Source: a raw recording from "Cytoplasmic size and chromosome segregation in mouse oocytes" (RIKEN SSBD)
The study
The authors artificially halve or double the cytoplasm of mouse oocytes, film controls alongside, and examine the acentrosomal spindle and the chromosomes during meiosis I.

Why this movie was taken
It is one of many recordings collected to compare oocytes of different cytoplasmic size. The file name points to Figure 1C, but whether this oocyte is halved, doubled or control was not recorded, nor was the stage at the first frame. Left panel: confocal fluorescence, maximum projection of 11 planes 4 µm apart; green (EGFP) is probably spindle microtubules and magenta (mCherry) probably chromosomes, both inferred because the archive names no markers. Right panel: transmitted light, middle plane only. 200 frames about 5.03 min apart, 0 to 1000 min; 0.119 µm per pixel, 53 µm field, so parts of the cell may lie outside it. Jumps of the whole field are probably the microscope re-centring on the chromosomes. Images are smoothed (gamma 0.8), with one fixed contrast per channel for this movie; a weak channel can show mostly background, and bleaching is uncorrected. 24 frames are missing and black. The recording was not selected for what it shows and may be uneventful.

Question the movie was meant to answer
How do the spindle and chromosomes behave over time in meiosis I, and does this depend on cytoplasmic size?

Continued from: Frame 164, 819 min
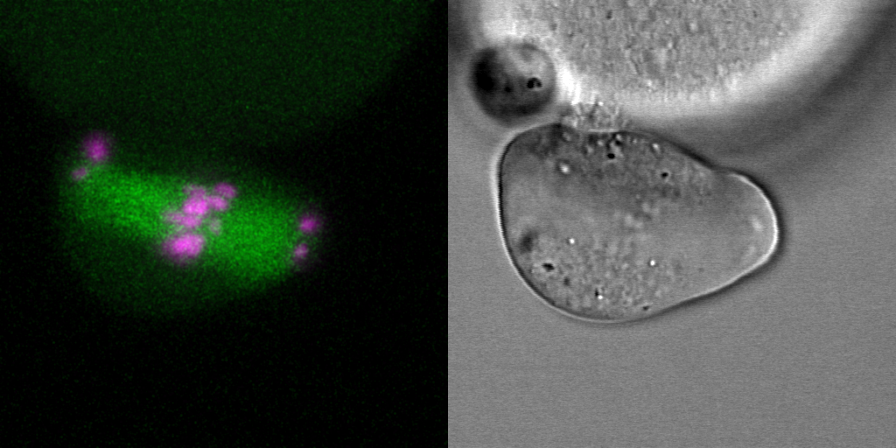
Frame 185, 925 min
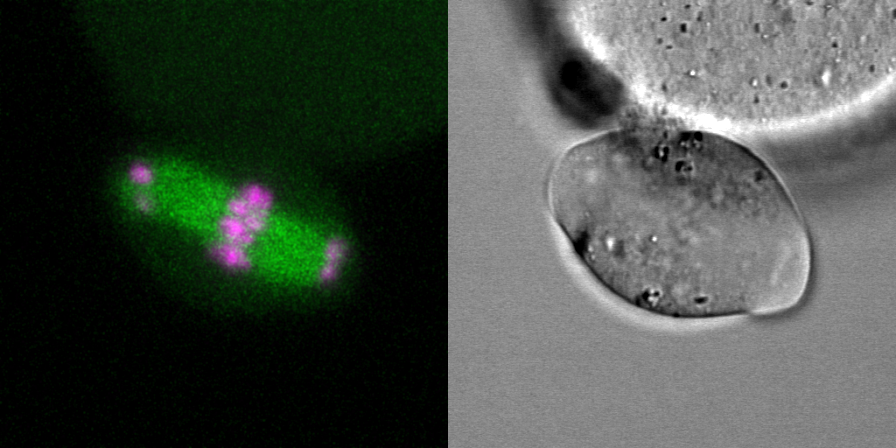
The polar body still holds its chromosomes in a metaphase-like state, but its stranded polar chromosomes are drawn in toward the spindle as the cortical bulges relax. The polar chromosome groups move from about 28 µm apart at 854 min to 24 µm at 925 min, while the microtubule spindle keeps nearly the same length, about 26–28 µm. Tilt alone would shorten both together, so these chromosomes have probably moved from just beyond the spindle ends onto them. The broad lobe flattens over the same period, while a bulge at the opposite pole peaks at 874 min and is gone by 905 min. Recovering cortical tension could be pressing the polar chromosomes inward, but force is not reported here. A small notched lobe at 925 min hints that the cortex remains active.

The central chromosomes form a narrower column about 10 µm long by 905–925 min, so the earlier loosening was reversible or partly tilt. Small chromosomes remain at both poles, still without congressing, and the undivided plate shows no anaphase. Alignment has improved without triggering division, which still fits either meiosis II-like arrest or a checkpoint held by the stranded chromosomes.

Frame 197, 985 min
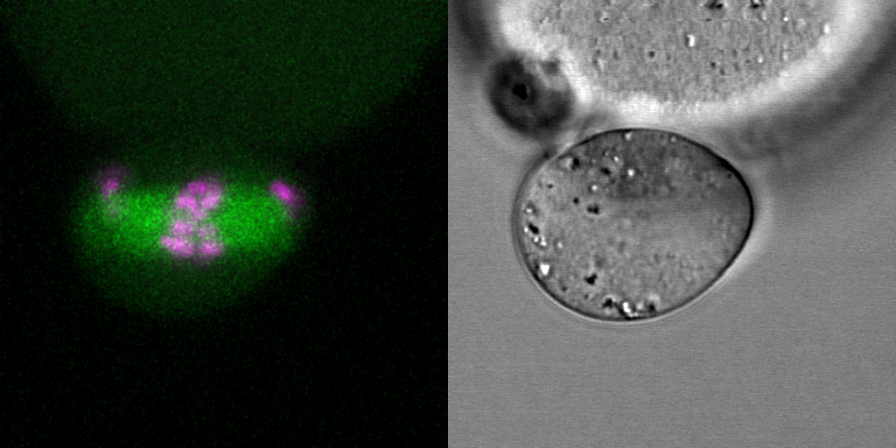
The polar body is rounding up as its cortex draws in the last bulge, and its spindle shortens without a clear anaphase. The lobe away from the oocyte juts out at 935 min, narrows to a knob at 955 min and is gone by 985 min, leaving a smooth cell about 28 by 23 µm. Actomyosin tension has probably become more even around the cell.

The polar chromosome groups go from about 24 to 21 µm apart, unsteadily, so tilt may contribute. Both now lie toward the oocyte side of the spindle axis, several micrometres off the line through the plate. The rounding cortex may be bowing the spindle or pushing these chromosomes aside, although rolling could look the same.

The central plate, narrow at 965 min, widens to about 7 µm by 985 min, with bodies paired across a small gap. Sister chromatids under tension, loosening, tilt or the very start of separation could each explain this. The stranded chromosomes still have not congressed, so prolonged arrest remains the better reading.

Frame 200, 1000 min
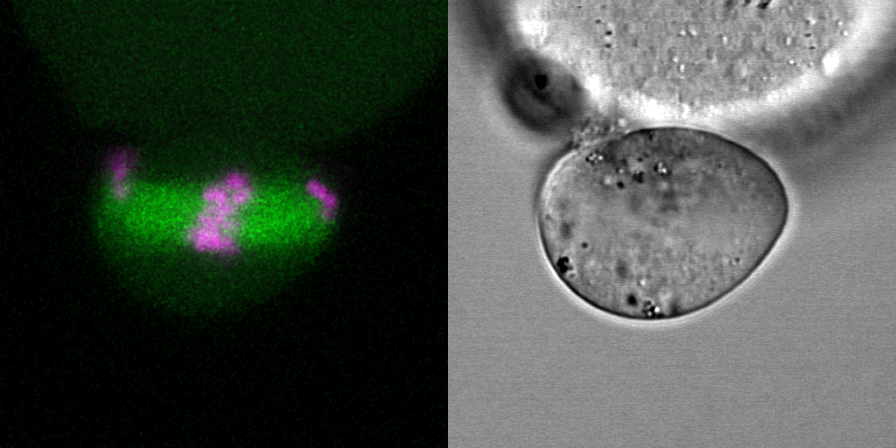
The polar body ends the recording still holding its chromosomes in a metaphase-like state, about five hours after most of them first gathered at the equator. The central plate does not divide: the small gap between paired bodies at 985 min closes by 1000 min, leaving a slightly oblique column about 10 µm long. That gap was therefore not the start of anaphase, but probably tilt or fluctuating tension across sister kinetochores.

The polar chromosome groups move from about 21 to 24 µm apart, and the cell lengthens slightly, from about 28 to 30 µm, becoming more pointed at one pole. Rounding was therefore not lasting, and spindle and cortex still seem coupled, although tilt could contribute. The stranded chromosomes never join the plate, so Emi2-type arrest and checkpoint signalling both remain possible.

Because the oocyte's own spindle stayed outside the field and its cytoplasmic size is unrecorded, this movie alone cannot show whether size affected alignment.

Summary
The mouse oocyte assembles a spindle without centrosomes, probably through chromatin-driven microtubule nucleation and organizing centres, and uses it to divide very unequally. It breaks down its germinal vesicle by 20–25 min and elongates a microtubule mass with bivalents along its flanks by 70 min. An off-centre spindle about 32–33 µm long forms by 95 min, parallel to the cortex, before most bivalents reach the equator at 196 min. It then shortens to about 25–27 µm, and alignment fluctuates until 412 min. From about 342 min the spindle pivots one pole toward the cortex. Anaphase I begins between 412 and 417 min with one brief laggard, and a large polar body forms by 432 min. The midzone narrows at the cleft, loosens and is no longer visible by 508 min.

Both cells then build new spindles around condensed chromosomes, without visible nuclear reformation. The oocyte's leaves view after 548 min. The polar body, at first probably rolling, gathers most of its chromosomes at the equator between 663 and 693 min, but others stay at both poles. No anaphase follows by 1000 min, which fits meiosis II-like arrest or checkpoint delay.

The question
The movie answers this partly. It shows meiosis I behaviour well: germinal vesicle at 0 min, elongation with chromosomes on the flanks at 70 min, loose alignment at 196–412 min, anaphase at 417–422 min and a midzone at 432–442 min. Alignment never became a lasting tight plate before anaphase. One chromosome lagged at 417 min and had rejoined its set by 422–432 min. The two sets carried similar chromosome signal, but chromosomes could not be counted, so segregation accuracy is unknown.

It cannot answer the size dependence alone. The diameter of about 56–60 µm, against about 70 µm in two other oocytes of the dataset, gives roughly half the volume, so halving is likely though unrecorded. Anaphase came at about 415 min here and in one 70 µm oocyte, about 520 min in the other, and about 620 min in another 56 µm oocyte, so timing does not sort by size in these four cells. Frames after 548 min concern the polar body.

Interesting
1. The polar body maintains a bipolar spindle for hours (563–1000 min). If both cells were spherical, it would hold roughly a tenth of the oocyte's volume, perhaps enough cytoplasm to sustain meiosis II-like arrest. In the two 70 µm oocytes, the polar bodies were irregular, with bent microtubule masses and scattered chromosomes and no such tidy plate in the frames examined. I am confident of the spindle, not of arrest. Cyclin B and Emi2 reporters, or egg activation, could test this across polar-body sizes and shapes.

2. Chromosomes remain at both poles from about 663 to 1000 min while most sit at the equator. They may lack bipolar attachment or be trapped beside the cortex; single chromatids are another possibility. Persistence is clear, though individual identities are not. Kinetochore labelling, Mad2 imaging and Mps1 inhibition could separate attachment failure, checkpoint delay and arrest.

3. The polar body elongates along its spindle (663–693 min), stops swinging, then bulges and partly rounds up. From 854 to 925 min its polar chromosomes draw in by about 4 µm while the spindle keeps its length; only later does the spindle itself shorten. Spindle force and actomyosin tension may shape each other; I am moderately sure of coupling, given tilt and rolling. Three-dimensional imaging with local nocodazole or myosin inhibition could show which leads.

